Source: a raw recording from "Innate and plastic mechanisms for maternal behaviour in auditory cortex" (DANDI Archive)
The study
The authors image calcium in excitatory or inhibitory neurons of the auditory cortex of female mice while playing pure tones, recorded pup distress calls, or calls morphed in tempo. They ask how much of the cortex's sensitivity to pup calls is innate, and how experience with pups and oxytocin affect it.

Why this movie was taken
Virgin females were co-housed with a mother and litter, tested for pup retrieval every 12 hours and imaged at several stages. This recording was made 24 h after this female first retrieved pups, with pure tones in half-octave steps. It is in vivo two-photon imaging of inhibitory neurons with a calcium indicator (type not recorded); a cell brightens as calcium rises with firing. Strain C57BL/6. One grey panel, about 0.26 s per frame, 0 to 59.14 s, an excerpt of a longer recording (raw frames 446-679 of 1450). Running mean of 3 frames (0.8 s), light smoothing, fixed contrast; no correction for motion or bleaching. Tone times are not stored, so no brightening can be matched to a sound. Scale not recorded; the picture may be rotated or mirrored.

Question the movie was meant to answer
Do inhibitory neurons change in calcium signal while tones are played, and if so which cells and when?

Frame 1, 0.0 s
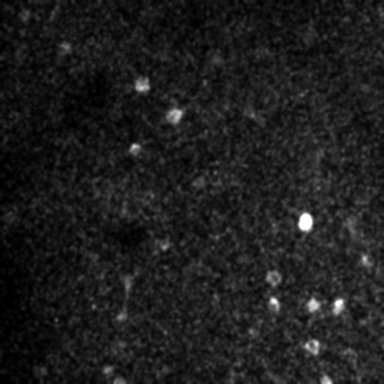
Inhibitory neurons of the auditory cortex are scattered through tissue that is mostly excitatory, and with the indicator confined to them, only about fifteen to twenty somata stand out while the excitatory majority stays dark. In other work, tones drive thalamic and local excitatory inputs onto such GABA-releasing cells. Their spikes open voltage-gated calcium channels, and the inhibition they release shapes the tuning and timing of their neighbours. This recording probes which of them respond to tones a day after this female first retrieved a pup.

At the start the population is unevenly lit. Several cells form rings around a dark centre, as expected when indicator fills the cytoplasm but is kept out of the nucleus, and this often marks a healthy neuron. One soma is filled and saturated; it may be firing strongly, or it may be overloaded with indicator that has entered its nucleus, and only its behaviour over time can help separate these. Most other somata are dim, and one faint cell shows a thin process, probably a dendrite. Dark patches in the neuropil are probably blood vessels. A single frame cannot separate activity from expression level or focal depth, so this is only a baseline.

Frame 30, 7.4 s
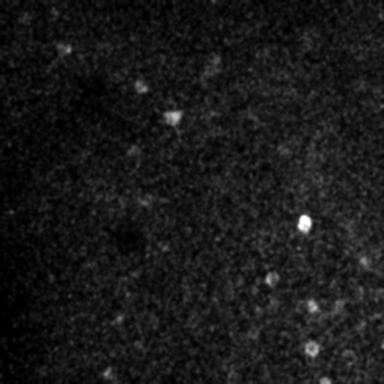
A subset of inhibitory neurons begins with high calcium and loses it together, as if a shared drive had just ended. The brightest soma, an upper soma that is brightest along its lower rim (a crescent), and the left cell of the row of three stay raised until about 2.2 to 2.4 s and then drop within roughly a second. The row's right cell fades from the start, and the cell at the lower edge peaks near 1.5 s; both are much lower by 3.6 s. These cells lie far apart, while the ring-shaped cell, the row's middle cell and the brightest upper soma do not fall with them, so a focus shift is an unlikely cause. A gradual fall fits calcium being pumped out and unbinding from the indicator once firing slows. Timing is not identical: a small upper soma has faded by 1.3 s, and a small cell at the field's edge peaks briefly around 2.3 s.

The brightest soma then reaches a low near 5.6 s, revealing a darker centre, and refills by 7.2 s, probably with renewed firing. The crescent-shaped soma makes a smaller rise at the same moment, which hints at recurring common input. The emptying and refilling weakens the earlier idea of indicator overload. Whether tones drove any of this cannot be told.

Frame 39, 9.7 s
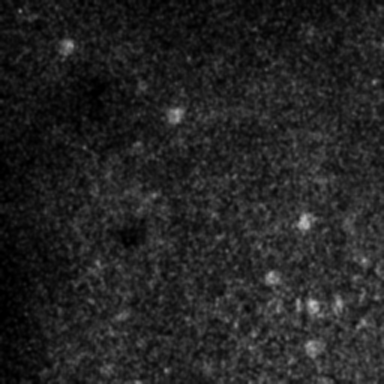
The brightest inhibitory neuron probably winds down its firing, and then calcium seems to rise across the neuropil as the tissue moves. That soma loses saturation between about 7.7 and 8.7 s, exposing a darker centre while a neighbouring ring-shaped cell stays fairly sharp, so this part of the fall fits calcium clearance. The crescent-shaped upper soma falls over the same time, again moving with it. This second decline further weakens the idea of an overloaded cell.

From about 9.2 s the neuropil brightens, and by 9.7 s it is roughly 40% above its earlier level over almost the whole field. Displacement swaps some processes for others and should not raise the average everywhere, so a shared calcium rise in inhibitory axons and dendrites is probable. The tissue also moves: the lower rings become diffuse discs, small profiles sharpen beside one cell, the brightest upper soma loses about a third of its signal and the outermost upper cell strengthens. Such mixed changes of shape and brightness fit a slightly different optical section. The brightest soma's last dimming therefore cannot be credited to firing alone.

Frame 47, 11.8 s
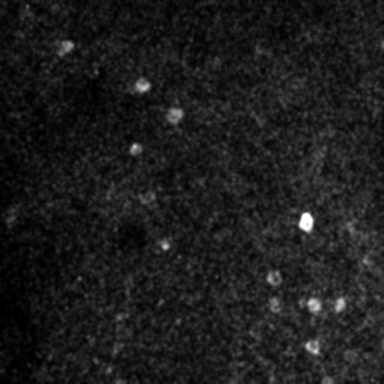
The same subset of inhibitory neurons that was high at the start probably fires together again, just after the neuropil surge. Between 9.7 and 10.8 s the brightest soma doubles in brightness and saturates, the row's left cell and the small upper soma rise about threefold, and the row's right cell about doubles. The crescent-shaped upper soma climbs more slowly, reaching more than four times its level by 11.8 s. The row's outer cells and these two upper somata were much fainter at 7.4 to 8.7 s, when neighbours were in focus, so a simple return to that depth would not make them this bright; calcium entry is more likely. The ring-shaped cell instead dims over the same second.

The tissue has not fully settled. It keeps sliding sideways by about a tenth of a soma's width, thin processes, probably dendrites, show near the dark patch at 10.5 s, and the lower rings regain dark centres only by about 11.5 s. The left cell of the row dips by 11.5 s, perhaps as calcium clears briefly or as the section shifts. Movement and joint firing could share a cause in arousal: in other mice, brief whisker and body twitches are represented by a subset of auditory cortical neurons (PMC13326863). No behaviour was recorded here.

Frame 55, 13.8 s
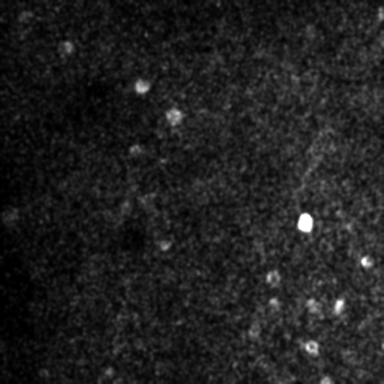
The active subset of inhibitory neurons stays engaged and draws in more cells, which probably fire within about half a second of each other. The small cell at the field's edge, faint at 12.0 s, is clearly lit by 12.5 s and strongest around 13.1 to 13.3 s, at more than four times its starting level. The two outer cells of the row of three also brighten by 12.5 s; the left one fades again by 13.8 s, while the right one peaks near 13.1 s and stays high. The brightest neuron remains saturated, so further rises would be hidden, and the crescent-shaped upper soma holds its high level. Meanwhile the row's middle cell falls by almost half, and the ring-shaped neighbour keeps its dark centre with little change until about 13.1 s. These mixed directions favour cell-specific calcium changes over one shared focus shift. Close timing could reflect common input, from a tone or from arousal, but the movie cannot say which.

In the upper group a small soma fades gradually, consistent with calcium clearance. From 13.3 s the neuropil brightens a second time, mainly around the lower group, and a thin process, probably a dendrite, appears at the brightest soma. Calcium spreading through active dendrites could produce both, though slight movement may contribute.

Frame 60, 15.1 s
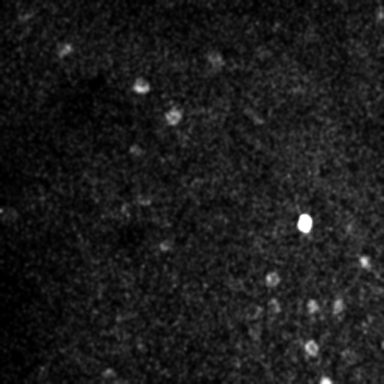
The joint activity of the inhibitory subset begins to end, with calcium falling at different times in different cells. The right cell of the row of three stays bright until about 14.3 s, then fades to a dim profile by 15.1 s. The small edge cell rises again to about 14.6 s before dropping. The crescent-shaped upper soma instead holds until about 14.8 s, and the cell at the lower edge climbs to its peak there, nearly doubling since 13.8 s, so one more member joins as others leave. The row's middle cell changes little. Staggered timing of this kind suits spiking that stops separately in each cell better than a single displacement.

The neuropil returns most of the way to its earlier level by 15.1 s. A thin process stands out from the brightest soma from about 14.1 s and weakens as the neuropil dims; it is probably that neuron's dendrite, carrying the same calcium rise, although a change of depth could also reveal it. The lowest ring-shaped cell softens slightly and a faint soma emerges in the upper group, so small drift remains possible. The brightest soma is still saturated, hiding its changes.

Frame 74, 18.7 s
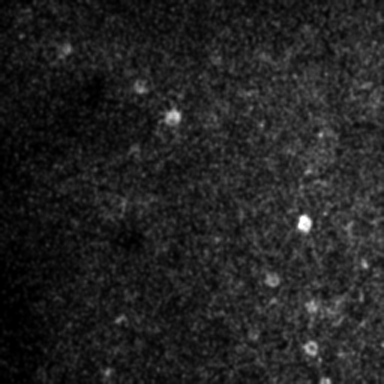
Calcium probably falls together in the inhibitory subset as its shared firing ends. The brightest soma is saturated until 15.6 s, shows a darker centre by 16.4 s and is dimmest around 17.4 s. The crescent-shaped upper soma, the small edge cell, the cell at the lower edge and the row's right cell all decline by about 16 s. The two lower ring-shaped cells change little and the close neighbour of the crescent-shaped soma stays lit, which favours calcium clearance over a focus shift. The drop is therefore shared by a subset, not by the whole population. The brightest soma then recovers by 18.4 s with little change in most of the others, probably with renewed spiking of its own.

From 18.4 s the neuropil brightens abruptly, and by 18.7 s it is about half again as bright around and above the brightest neuron, with short thread-like profiles appearing. This is probably calcium rising in many inhibitory dendrites and axons through shared input. The lowest cell keeps a crisp ring, arguing against a large displacement, but other somata blur, so slight motion could also bring some processes into focus.

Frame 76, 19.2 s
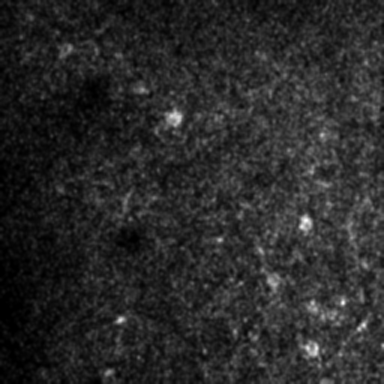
Calcium probably surges through the axons and dendrites of many inhibitory neurons at once. By 19.2 s the neuropil is about 55% brighter than at rest over almost the whole field, yet the net signal of the ring-shaped cell is unchanged and the sideways shift is under a tenth of a soma's width. In other work a depth shift of a few micrometres made some boutons brighter and others dimmer while changing somata little (PMC7318612), so displacement alone should not lift the whole field. Neuropil calcium in another interneuron type, in striatum, reports the cells' collective firing (PMC6338468). Thin processes stand out across the tissue: one lies in line with the ring-shaped cell and is probably its dendrite, another runs obliquely near the lowest cell, and the one beside the dark patch returns.

Some displacement probably accompanies the surge, because the ring-shaped cell turns diffuse and the lowest cell's ring thickens. The brightest neuron loses about 40% of its signal between 18.4 and 19.2 s, faster than its previous clearance, so its dip is probably partly movement, although a brief pause in firing cannot be excluded. A movement or arousal signal could produce both the surge and the shift, but no behaviour was recorded.

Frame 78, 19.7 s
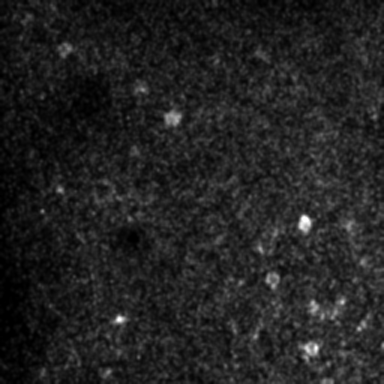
The shared calcium surge in the inhibitory neuropil is now fading, about as fast as it came. The neuropil loses more than half of its gain between 19.2 and 19.7 s, the process beside the dark patch and the thread near the outermost upper cell weaken, and the oblique process near the lowest cell dims. Calcium generally clears quickly from thin processes because their volume is small, which suits so brief an event.

The somata do not simply follow the neuropil. The brightest neuron refills to a smooth, nearly saturated profile and the ring-shaped cell below it changes from a diffuse patch at 19.5 s to a clear ring, so a small displacement is also reversing and explains part of the earlier dip. A compact profile far from the lower group keeps brightening and peaks at 19.7 s, about half a second after the neuropil. That delay could mean its calcium rises later, although it could also lie at a depth crossed during the return. The brightest upper soma dims as the others recover; its calcium may be falling, but its position relative to focus could explain this too.

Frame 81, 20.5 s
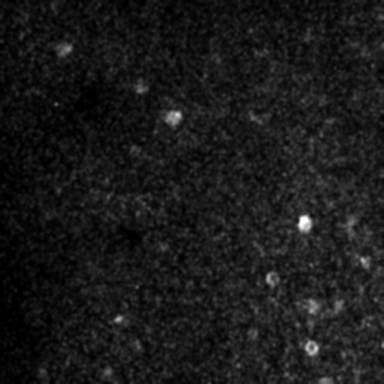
The neuropil calcium surge ends and the inhibitory somata return to an ordinary, unevenly active state. By 20.5 s the neuropil is back at its earlier level, having been raised for about two seconds in all. The oblique process near the lowest cell loses its linear form, and the beaded fragments just above it give way to two soft, dim somata, which are the middle and right cells of the row of three. The lowest cell goes from a thick, irregular profile at 19.7 s to a crisp ring with a dark nucleus by 20.2 s, so any small displacement has reversed as well. The running average probably makes this recovery look more gradual than it was.

Two small cells beyond the brightest neuron strengthen slightly between 19.7 and 20.5 s, the one close beside it and the one at the field's edge, while the ring-shaped cell, already in focus, changes little. Their calcium may be rising, but they could equally be coming into focus. The compact profile far from the lower group halves in brightness, consistent with clearance after its late peak. The brightest neuron stays high.

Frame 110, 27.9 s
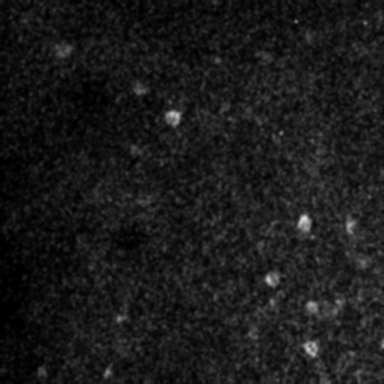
The brightest inhibitory neuron probably goes through one cycle of slowing and renewed firing. It leaves saturation by 23.0 s and is dimmest near 23.8 s, doubles to saturation by 25.3 s, then declines through 27.6 s, exposing a darker centre. A rise within about a second and a half and a slower fall suit calcium entry with a spike burst followed by clearance. At the minimum the ring-shaped cell below still shows its dark nucleus, which favours calcium over displacement. The lowest cell's ring is crisp at 20.5 and 25.3 s and softer between, so small depth changes may exaggerate the swing.

A few neighbours take part. The cell at the lower edge rises with the brightest neuron at 24.6 s, and the middle cell of the row of three follows, reaching a peak near 26.1 s at more than twice its low; shared input is possible. The small cell close beside the brightest neuron, a different cell from the edge cell that rose at 13 s, becomes clearest only at 27.6 s, as the brightest neuron dims. Its calcium is probably rising, though its sharper edge also allows refocusing. The crescent-shaped upper soma changes little. The brightest upper soma stays lit throughout, and the earlier neuropil surge does not recur.

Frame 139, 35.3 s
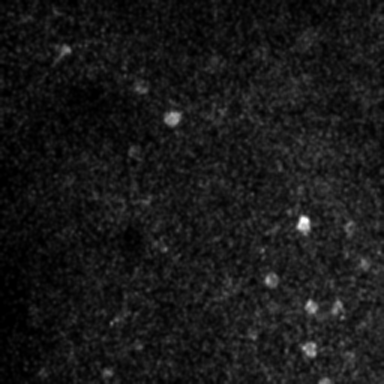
The brightest inhibitory neuron probably fires a fresh burst, one of its clearest activity-like events. Its calcium falls until it is a dim ring between 30.5 and 31.7 s, then the soma more than doubles, saturating by 32.8 s and peaking near 33.3 s. It declines from about 33.8 s, with a brief plateau near 34.8 s. The ring-shaped cell below it does not brighten over that jump, and both cells are cut through their nuclei beforehand, so displacement is a poor explanation. A quick rise and slower fall fit spike-driven calcium entry followed by clearance, and the repeated swings argue further against indicator overload.

The row's middle cell, the left of the soft pair above the lowest cell, also strengthens between 31.7 and 33.0 s, perhaps through shared input. The cell close beside the brightest neuron instead fades by 29.2 s and recovers only faintly near 32.5 s, so its earlier rise did not last.

By 35.3 s the outermost upper soma shows a tapering process, probably a dendrite, and the brightest upper soma has lost its ring. Slight depth drift probably explains these changes.

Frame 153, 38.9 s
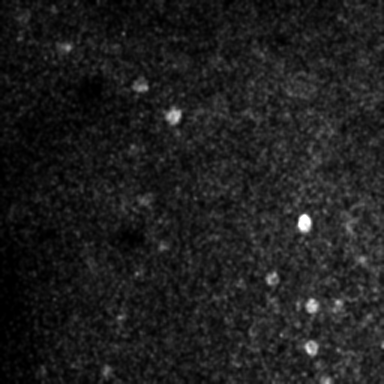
The brightest inhibitory neuron probably finishes clearing calcium from its last burst and then fires again, this time together with several other cells. Its soma dims until about 37.4 s, exposing a darker centre, and is saturated again by 38.9 s. The ring-shaped cell below turns diffuse at 36.6 to 37.1 s, so the minimum may be slightly exaggerated. That cell has its dark nucleus back by 37.6 s, yet the brightest neuron keeps climbing while its neighbour gains little, which favours spike-driven calcium entry. Its last three rises come about eight and then six seconds apart, too few and too uneven to establish a rhythm or a link to tones.

The crescent-shaped upper soma doubles between 37.6 and 38.7 s and the row's middle cell also strengthens clearly, while the small cell close beside the brightest neuron peaks briefly near 38.1 s. The crescent-shaped and brightest neurons also rose and fell together in the first 16 seconds, so shared input to a subset is the better explanation. The neuropil starts to brighten from about 37.9 s. The lowest cell's ring sharpens and the outermost upper cell loses its dendrite-like process, so slight refocusing may add to the changes.

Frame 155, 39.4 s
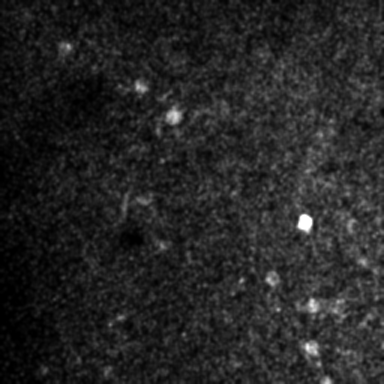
Calcium probably surges again through the inhibitory neuropil, this time while the brightest neuron and its partners are also active. Over half a second the neuropil climbs steeply, and by 39.4 s it is about 45% above rest across nearly the whole field. The process beside the dark patch, seen in the earlier surge, emerges by 39.2 s and is distinct by 39.4 s. The ring-shaped cell keeps its dark nucleus, the brightest upper soma keeps its shape, and the tissue barely moves sideways, so displacement is a weak explanation for brightening on this scale. The lowest cell's ring does fill in and become irregular with a short extension, probably a dendrite, so a small shift or a calcium rise in that cell remains possible.

The brightest neuron behaves differently from the 19.2 s surge, when it dimmed: it is now uniformly saturated and broader, and the crescent-shaped upper soma goes on strengthening. Continued spike-driven calcium entry could explain this, since saturation widens a cell's apparent outline. A surge in processes that can come with or without these somata suggests that much of the neuropil signal belongs to other inhibitory neurons, perhaps out of the plane.

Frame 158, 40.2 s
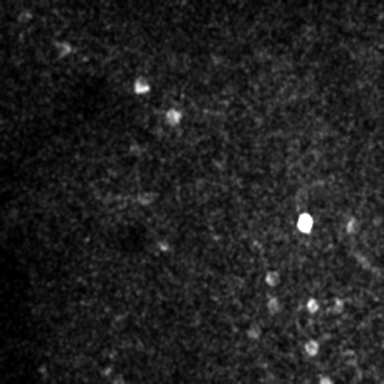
As the neuropil surge declines, inhibitory somata in both groups probably fire together. The crescent-shaped upper soma nearly doubles between 39.4 and 40.2 s while the bright soma next to it stays steady. The left cell of the row of three and the dim soma below it emerge by 39.9 s, the small cell close beside the brightest neuron strengthens stepwise, and the cell at the lower edge brightens too. The row's left cell and the crescent-shaped soma were also raised together at 12 to 13 s. The ring-shaped cell and the lowest cell stay in focus as rings, so near-simultaneous calcium entry explains these rises better than refocusing, although small movement could add to the faintest of them.

The brightest neuron stays saturated throughout, consistent with calcium remaining high after its last rise, though any further change is hidden. A faint arched process close to its upper side becomes clearer from 39.7 s as the surrounding neuropil dims, and is probably this cell's dendrite. The process beside the dark patch persists at 39.7 s but is gone by about 39.9 s, in step with the falling neuropil. The joint firing therefore outlasts the surge, as it did after the one near 9.7 s.

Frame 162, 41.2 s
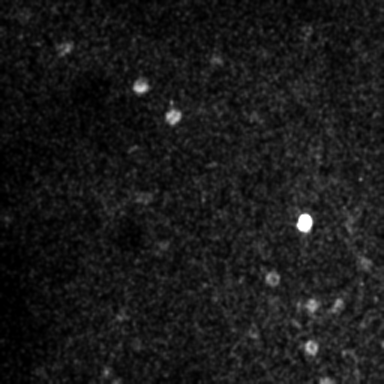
The joint firing peaks and then breaks up, leaving the brightest inhibitory neuron active on its own. The crescent-shaped upper soma reaches its maximum near 40.6 s, about five times its level at 37 s, and has lost nearly a third of that by 41.2 s. The row's left cell, the small cell close beside the brightest neuron and the cell at the lower edge all fall over the same second, the first two almost to background, and the row's middle cell dims as well. The ring-shaped cell keeps its dark nucleus and the upper neighbour of the crescent-shaped soma stays lit, so calcium clearance after a short shared burst is the likely cause.

The neuropil is back at rest by 41.2 s, and with it go the arched process, apart from a faint stub at the soma, and the oblique process near the edge cell. Processes that vanish with their population's calcium were probably visible because they were active, though slight settling of the tissue could contribute. The brightest neuron remains saturated. It therefore either keeps firing after its partners stop or is still clearing a larger load that saturation hides.

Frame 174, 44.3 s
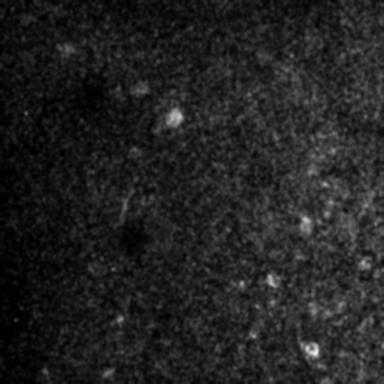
The brightest inhibitory neuron is probably clearing calcium after its long burst, giving the cleanest decay so far. Its saturated profile narrows from 41.7 s, loses saturation around 42.8 to 43.3 s, and is a dim disc with a darker centre by 43.8 s. Until then the ring-shaped cell below keeps its dark nucleus and the neuropil stays dark, so focus loss is a poor explanation. A smooth fall over about two seconds fits calcium being pumped out with little renewed firing. The crescent-shaped upper soma completes its fall while its bright neighbour holds, and the row's middle cell dims by 43.8 s, so these active cells go quiet within a few seconds of each other.

By 44.3 s the neuropil brightens again, by more than half around and above the brightest neuron in half a second. The process beside the dark patch returns with it, as in the two previous strong surges. The ring-shaped and lowest cells keep their dark nuclei, so a shared calcium rise in inhibitory processes is more likely than a displacement, though the ring-shaped cell becomes uneven and slight motion may be present. The lowest cell brightens and shows a thin extension, probably a dendrite, which suggests that it takes part. The brightest neuron does not; its last dimming may be continued clearance or movement.

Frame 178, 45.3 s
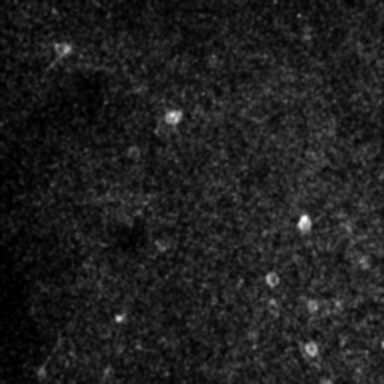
The neuropil calcium surge peaks near 44.5 s, about 55% above rest across nearly the whole field, and has mostly subsided by 45.3 s, while some inhibitory somata respond later. The ring-shaped cell and the lowest cell keep their dark nuclei, and the ring-shaped cell's brightness barely changes, so a shared rise in axons and dendrites remains the better explanation. The process beside the dark patch weakens by 44.8 s and is nearly gone by 45.1 s, and the lowest cell loses its extension.

The brightest neuron climbs from its low at 44.5 s to well over one and a half times that by 45.3 s, probably as it begins firing again; the end of a small displacement could add to this. The outermost upper soma nearly doubles and gains a tapering process, and another thin process appears at a far lower cell; both are probably dendrites, and calcium rising in the cell and its dendrite together could explain the first, as could a slightly different section. The compact profile beyond the dark patch peaks around 45.1 s, about half a second after the neuropil, the same order as at 19.2 to 19.7 s. A repeat of that delay supports a late calcium rise over a chance of focus, though two cases are few.

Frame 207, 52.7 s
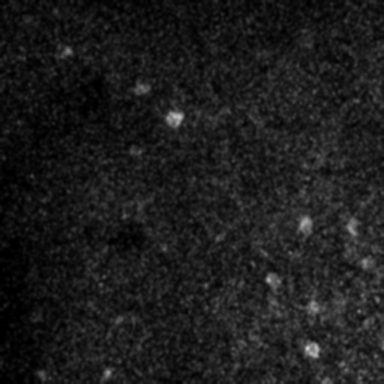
The brightest inhibitory neuron probably fires another burst and then clears its calcium. After a small peak at 45.6 s it dims to a ring-like profile at 46.6 s, rises by more than half to saturation by 47.6 to 47.9 s, declines in steps through 51.2 s and is a dim disc by 52.7 s. The ring-shaped cell below does not brighten with the rise and keeps a crisp dark nucleus at 51.5 s, so the early decline fits clearance. Two rises within about two seconds of each other do not fit the earlier spacing of six to eight seconds, which weakens any idea of a regular drive.

Other cells join briefly. The crescent-shaped upper soma makes a small rise near 47.9 s, and the row's left cell and the lower-edge cell both peak near 48.6 s, so part of the subset that acted together earlier is weakly recruited. The row's middle cell peaks later, near 51.2 s, then fades. Between 51.7 and 52.7 s the tissue slides sideways more than at any other time after the first quarter-minute, and the ring-shaped cell fills in, so displacement probably exaggerates the brightest neuron's final drop. The neuropil gains only slightly meanwhile, which shows that sideways movement of this size does not by itself produce a surge. The small cell close beside the brightest neuron is clearest at 52.7 s; that may be refocusing.

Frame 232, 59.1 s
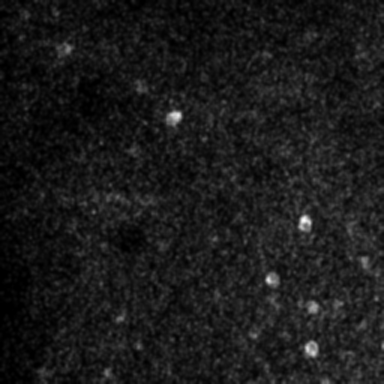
The brightest inhibitory neuron probably fires again, more modestly than in its earlier bursts. It doubles from a dim disc at 52.7 s to a bright profile by 54.8 s, dips slightly near 55.8 s and stays fairly high to about 57 s, but its darker centre remains visible, so calcium probably peaks lower. The ring-shaped cell below regains its nucleus by 54.8 s without brightening, so refocusing may add to the rise but hardly explains all of it. The row's middle cell strengthens by 54.8 s and the crescent-shaped upper soma a little by 55.6 s, again in loose company with the brightest neuron. The small cell close beside the brightest neuron fades by 53.8 s and stays faint.

Near 58 s the order reverses: the brightest neuron falls to a low at 58.4 s while the ring-shaped cell, fairly steady until now, brightens by more than half and its centre fills. Its calcium may finally be rising, because the lowest cell keeps a crisp ring at that moment, but the filled nucleus also allows a shift of section. By 59.1 s the brightest neuron is recovering.

Overall, the brightest neuron and the crescent-shaped soma give the strongest evidence of activity, rising and falling together in several episodes. None of it can be tied to tones.

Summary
Inhibitory neurons receive excitation from thalamus and cortex; in other work, the inhibition they release shapes their neighbours' tuning. Their spikes admit calcium, which is then pumped out, so the indicator rises quickly and falls more slowly. Here a sparse population showed three kinds of change. First, the brightest neuron cycled repeatedly, with peaks near 7, 13, 18, 25, 33, 41, 48 and 55 s; its swings exposed a darker centre, arguing against indicator overload. Second, a scattered subset was raised with it in three episodes, from 0 to about 2.5 s, about 10 to 15.5 s and 38 to 42 s: the crescent-shaped upper soma in all three, with the outer cells of the row of three, the lower-edge cell, the small upper soma and the edge cell joining some of them. The ring-shaped cell stayed fairly constant until the last seconds. Third, the neuropil brightened by about 40 to 55% across almost the whole field for one to two seconds near 9.9, 19.2, 39.4 and 44.5 s, and less strongly near 13.8 s, probably through shared calcium rises in inhibitory axons and dendrites. Tissue movement was real, most clearly near 10 to 13 and 52.5 s, but small, and it explains only some of the blurring and dimming.

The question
Yes for change; sound responses remain untested. The brightest neuron very probably changes its calcium: its rise from about 31.7 to 33 s and its fall from 41.7 to 43.8 s occur while its ring-shaped neighbour stays nearly constant and cut through its nucleus. The crescent-shaped upper soma also very probably does, tracking the brightest neuron across the field (correlation 0.82; 0.79 without the neuropil surges) and peaking at 40.7 s. Changes in the row's outer cells and small upper soma at 10 to 15 s, the edge cell at 2.3 and 12 to 15 s, and the lower-edge cell near 1.5 and 14.8 s are probable. Those in the row's middle cell and the small cell close beside the brightest neuron are only possible. The ring-shaped cell did not follow the brightest neuron (correlation -0.08). Saturation hides the brightest neuron's peaks. Without tone times, the movie cannot show whether any cell responded to sound, or whether retrieval experience altered it.

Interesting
1. A subset of inhibitory neurons rises and falls together over seconds. What appear to be the same brightest and crescent-shaped cells were also correlated (0.78) in this mouse's earlier recording with pup calls, so the pairing is probably not a feature of the tones. Shared arousal or common input could drive it; in auditory cortex, individual somatostatin neurons can be raised or lowered by arousal (PMC10216262). Confidence in the co-activity is fairly high, in its cause low. Pupil and face tracking, with tone times, would test it.

2. The neuropil surges spread over almost the whole field while the lower ring-shaped cells do not scale with them, which argues against a change in light or detector gain, and the largest late sideways shift came with only an 8% rise. Neuropil calcium reports collective firing in striatal cholinergic interneurons (PMC6338468). Similar surges occur in the earlier recording of this mouse. Confidence in a shared calcium rise is moderate, because some depth shift occurs too. A calcium-insensitive marker would separate them, and video would show whether the mouse twitches at these moments.

3. The brightest and crescent-shaped neurons may belong to one inhibitory type, since in visual cortex inhibitory cells of similar transcriptomic type tend to be correlated (PMC9279161). Confidence is very low. Staining for parvalbumin, somatostatin and VIP after imaging would test it, with silent periods separating spontaneous from tone-driven firing.

